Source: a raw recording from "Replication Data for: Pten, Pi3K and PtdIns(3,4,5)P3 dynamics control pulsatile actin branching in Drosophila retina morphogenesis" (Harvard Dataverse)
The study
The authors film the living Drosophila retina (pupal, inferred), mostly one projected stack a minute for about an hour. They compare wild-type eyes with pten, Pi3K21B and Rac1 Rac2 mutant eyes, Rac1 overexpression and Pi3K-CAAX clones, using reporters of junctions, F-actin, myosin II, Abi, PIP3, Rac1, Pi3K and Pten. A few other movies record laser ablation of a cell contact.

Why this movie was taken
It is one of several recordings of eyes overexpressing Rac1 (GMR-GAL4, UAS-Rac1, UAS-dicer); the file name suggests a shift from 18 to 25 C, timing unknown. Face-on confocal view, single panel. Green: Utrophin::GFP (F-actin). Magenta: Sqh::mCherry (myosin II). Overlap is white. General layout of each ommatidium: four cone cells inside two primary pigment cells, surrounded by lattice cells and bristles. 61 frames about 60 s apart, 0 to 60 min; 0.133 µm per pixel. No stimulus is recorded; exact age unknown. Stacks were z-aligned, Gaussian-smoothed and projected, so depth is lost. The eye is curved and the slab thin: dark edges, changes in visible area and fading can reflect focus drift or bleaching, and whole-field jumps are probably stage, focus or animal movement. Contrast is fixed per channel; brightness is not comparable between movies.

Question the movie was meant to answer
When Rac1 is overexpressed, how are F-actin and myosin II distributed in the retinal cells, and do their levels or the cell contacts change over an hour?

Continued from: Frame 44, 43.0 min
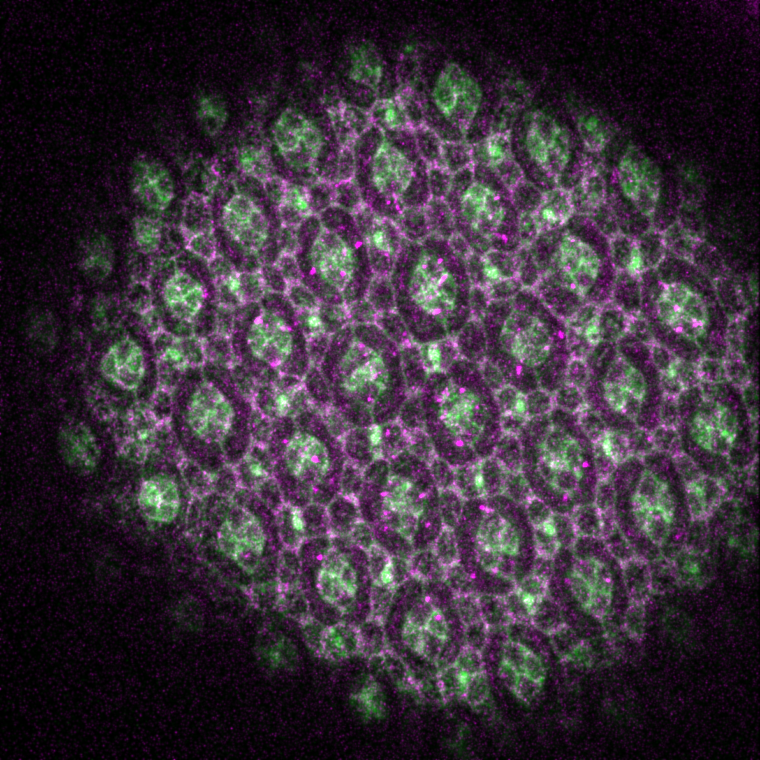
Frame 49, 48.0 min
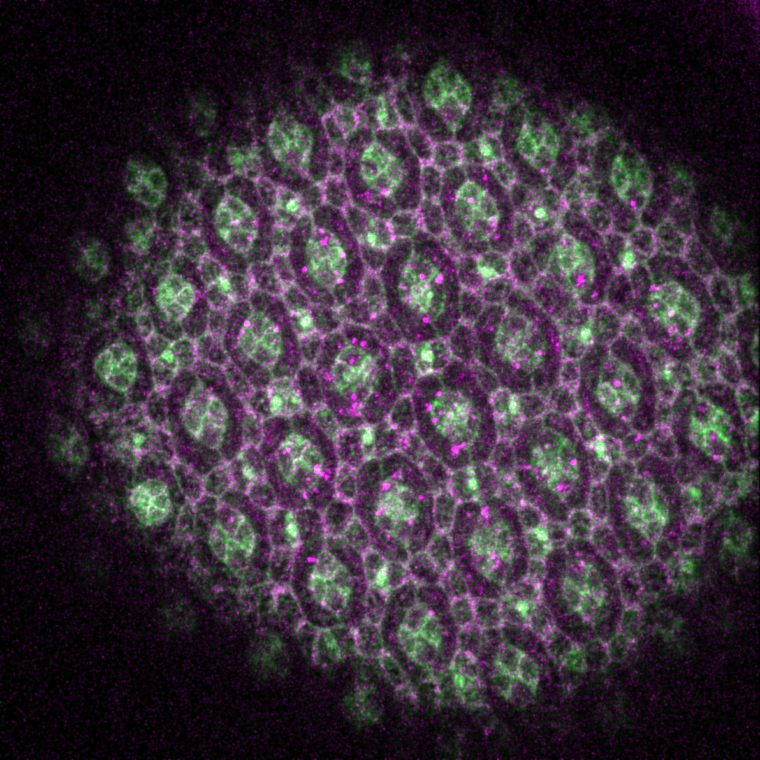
The retina sends a burst of probable Sqh::mCherry vesicles into the central ommatidium while its cell pattern stays put. This cone group, with few bright puncta at 43 minutes, begins gaining spots at one pole at 46. By 47 they ring its cone border and crowd that pole, where puncta had also gathered briefly at 35, and by 48 the crowd has loosened into spots at both poles and in the primary pigment ring. Such a rapid rise probably reflects vesicles moving up from deeper cytoplasm or larger compartments breaking up, since new synthesis seems too slow.

The ommatidium beside it keeps a bright spot near one pole for most of this time, joined by others at 48, which fits docking followed by local gathering. Another neighbour's puncta scatter around its cones at 45, then collect along one side. None of these cone groups visibly constricts, so contractile pulses remain unlikely.

The central cone apices now carry about a tenth less F-actin than at 30–39 minutes, as their dense patch thins. Lattice outlines retain F-actin and myosin II with no clear neighbour exchange, and the lattice contact that had shortened by 40 is back to about 2.4 µm.

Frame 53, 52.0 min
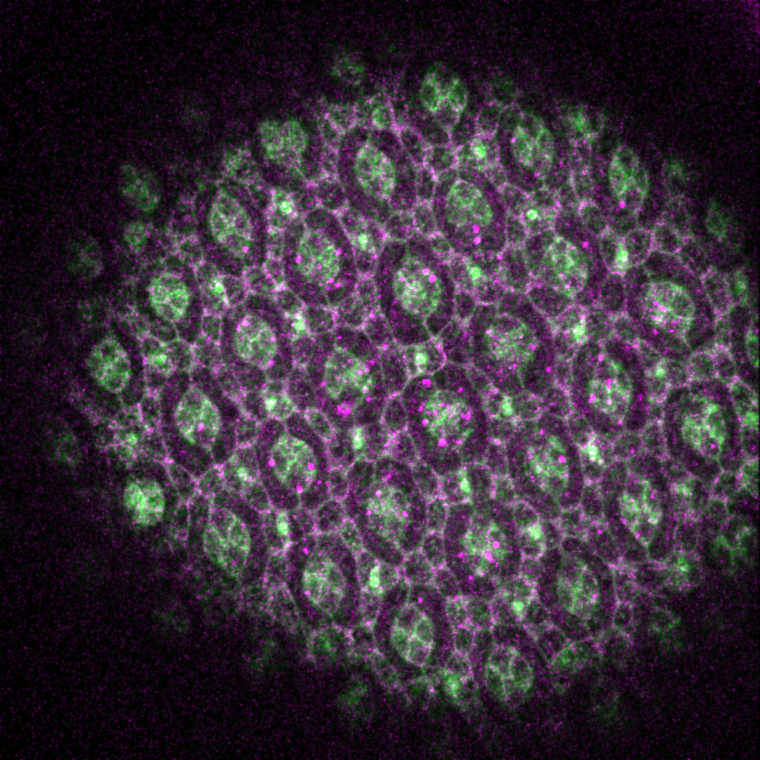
The central ommatidium condenses last interval's vesicle burst into one site while its cone apices lose F-actin, and a new gathering builds in the ommatidium beside it. In the central group, scattered Sqh::mCherry spots give way by 49 minutes to a compact cluster just beyond one cone pole, apparently in the primary pigment cells. It stays there through 52, looser and dimmer. Clustering or fusion of vesicles at a docking site would fit, as would loss of the other spots into deeper cytoplasm. Over the same minutes its dense actin patch thins further, leaving the cone apices about a fifth below their 30–39 minute level. The pigment ring around them has not dimmed, so bleaching cannot explain it; local disassembly or slight sinking of these apices could.

The neighbour's polar spot is not permanently docked: a spot lies beyond that pole at 50 and back at the cone edge at 51, and by 52 several bright spots cover the cone border and apices. Two other groups meanwhile each keep a single spot at one side of their cone borders, so parking and movement coexist.

Cone groups do not constrict with either gathering. Lattice outlines retain F-actin and myosin II, with no clear neighbour exchange.

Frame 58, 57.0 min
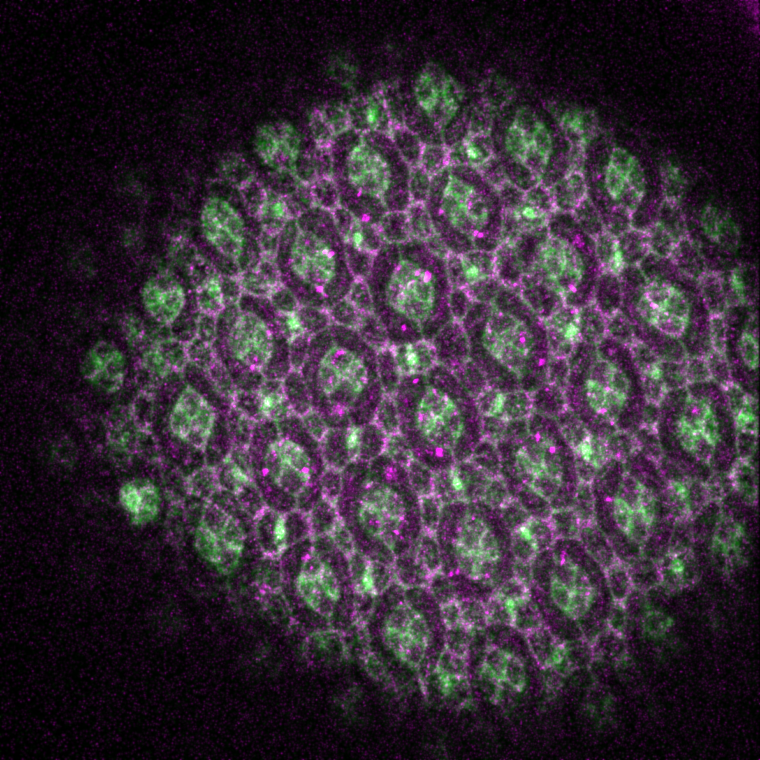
The central ommatidium keeps its polar docking site while its cone apices go on losing F-actin, and the gathering in the ommatidium beside it disperses. The central cluster stays beyond its cone pole through 57 minutes, dimming at 54, brightening at 55 and dimming again. About eight minutes in one place since it condensed suggests a tethered compartment, with its brightness varying through vesicle exchange or small movements in depth. Across these cone apices F-actin is now about a quarter below its 30–39 minute level and diffuse myosin II has fallen too, so sister-cell borders stand out by 55–57. Two adjacent groups have changed little, which points to a local change rather than bleaching.

The neighbouring group's apices lose many of their Sqh::mCherry spots over 53 to 55 minutes. By 57 a bright spot remains at one pole, with another in the primary pigment ring beyond the opposite pole. A third ommatidium's scattered border spots give way to one bright polar spot at 55, which is smaller by 57. Yet another builds a cluster beyond its own pole and holds it through 57. Gathering at poles thus recurs, but without cone constriction, so vesicle traffic still fits better than contraction. Lattice outlines retain F-actin and myosin II, with no clear neighbour exchange.

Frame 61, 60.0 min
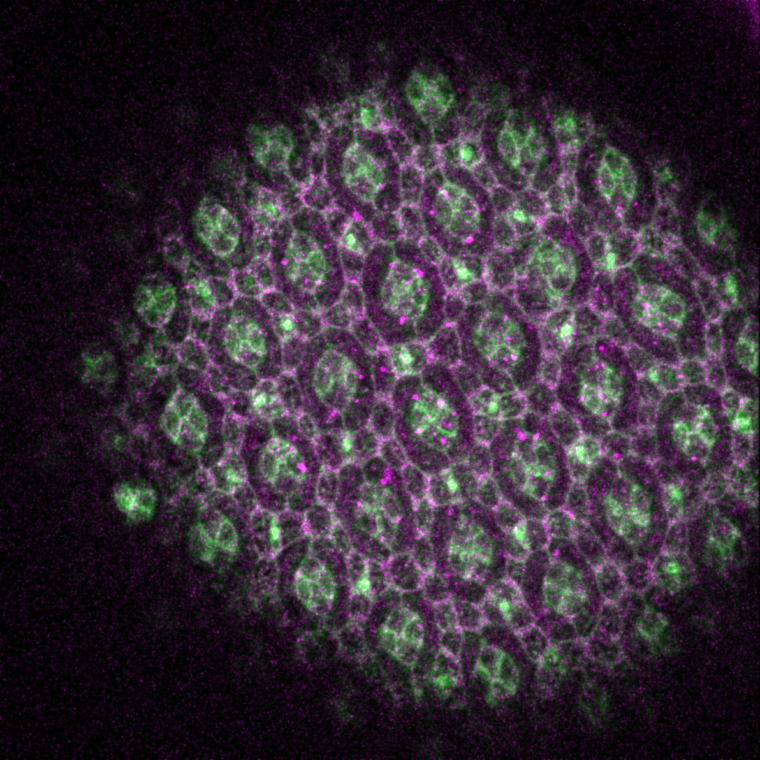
The retina ends the hour still exchanging probable Sqh::mCherry vesicles between primary pigment cells and cone borders. In one ommatidium near the centre, a spot in the pigment ring at 57 minutes is gone by 58, when one appears at the adjacent cone pole and stays through 60. Inward transport followed by docking would fit, though identity is unproven. Its neighbour loses a bright polar spot by 60 but keeps smaller ones over its cones, while another holds its polar spot throughout. The central group's long-lived polar cluster is now faint, so that site too is probably temporary.

That group's cone F-actin is almost 30% below its 30–39 minute level, with sister-cell borders showing through thinned mesh. Its outline has not shrunk, so the mesh was lost without constriction. Lattice outlines keep F-actin and myosin II, with no clear neighbour exchange. Over the hour, then, this Rac1-overexpressing eye combines cone-rich, restless F-actin and junctional myosin with fixed neighbours, while lattice-cell areas and contacts rise and fall. Whether Rac1 changes those fluctuations needs matched measurements.

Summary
The retina is an epithelium of repeated ommatidia: four cone cells inside two primary pigment cells, with lattice cells and bristle groups between units. In epithelia generally, Rac1-driven branched actin expands contacts and myosin II shortens them. Here the cytoskeleton turned over for an hour while cells kept their neighbours. Lattice cells were not static: 21 followed cells each varied about 1.5-fold in apical area, out of step. One grew from about 12 µm² at 4 min to 16 at 13 and was back near 10 by 23; another went from 14 at 20 to 20 at 28 and 12 at 40. Cone-cell F-actin shifted between diffuse mesh, local patches and sharp sister-cell borders, with neighbouring groups out of step. From about 40 min the central group lost its dense patch, ending almost 30% below its 30–39 min level. Sqh::mCherry puncta, probably vesicles, regrouped within minutes. One stayed at the side of an ommatidium from about 15 to 33 min, then possibly moved inward; another possibly moved outward at 42–43. A burst filled the same central group at 46–47 min, condensed beyond a cone pole from 49 and was faint by 60.

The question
Partly answered. In this eye, F-actin is richest in cone cells and bristle-group spots and low over the primary pigment apices. Lattice outlines carry both F-actin and myosin II. Diffuse myosin signal is about 1.6 times higher over cone than primary pigment apices, though some F-actin reporter crosstalk is possible. Bright myosin puncta, mostly without F-actin, lie around cones and in pigment cells. Wild-type eyes in this dataset share the cone-rich, pigment-poor F-actin pattern, so it is not a Rac1 effect. Averaged over the central field, F-actin fell about 4% and myosin II about 7%, which bleaching could explain; the central cone group's larger loss was local. Lattice contacts lengthened and shortened by several tenths of a micrometre to about 1 µm without a clear neighbour exchange. Without matched measurements in wild type, the movie cannot show whether Rac1 changed these fluctuations.

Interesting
1. Sqh::mCherry puncta gather, park and disperse without cone constriction, and a second Rac1-overexpressing eye has them too. They may be lysosomes, since mCherry stays fluorescent there (PMC3931630). Movement is clear; identity is moderately likely, and transfer between cells is unproven. Test with Sqh::GFP, lysosome and endosome markers, faster stacks and microtubule depolymerisation.

2. One cone group lost apical F-actin and diffuse myosin as puncta gathered at its pole, while two adjacent groups held steady. This could be local loss of branched actin, or sinking of those apices. The loss is clear; the link to the puncta is a guess from one group. Test by imaging Abi with F-actin in unprojected stacks, with and without Arp2/3 inhibition.

3. Lattice cells expand and shrink over roughly 10–20 minutes, each on its own schedule. Pulses of medial actomyosin and junction oscillations are known in these cells (PMC12848579). Fluctuation is clear, but whether extra Rac1 alters its size or rhythm is open. Test by measuring cell areas and contacts in wild-type eyes of the same age with the same reporters.

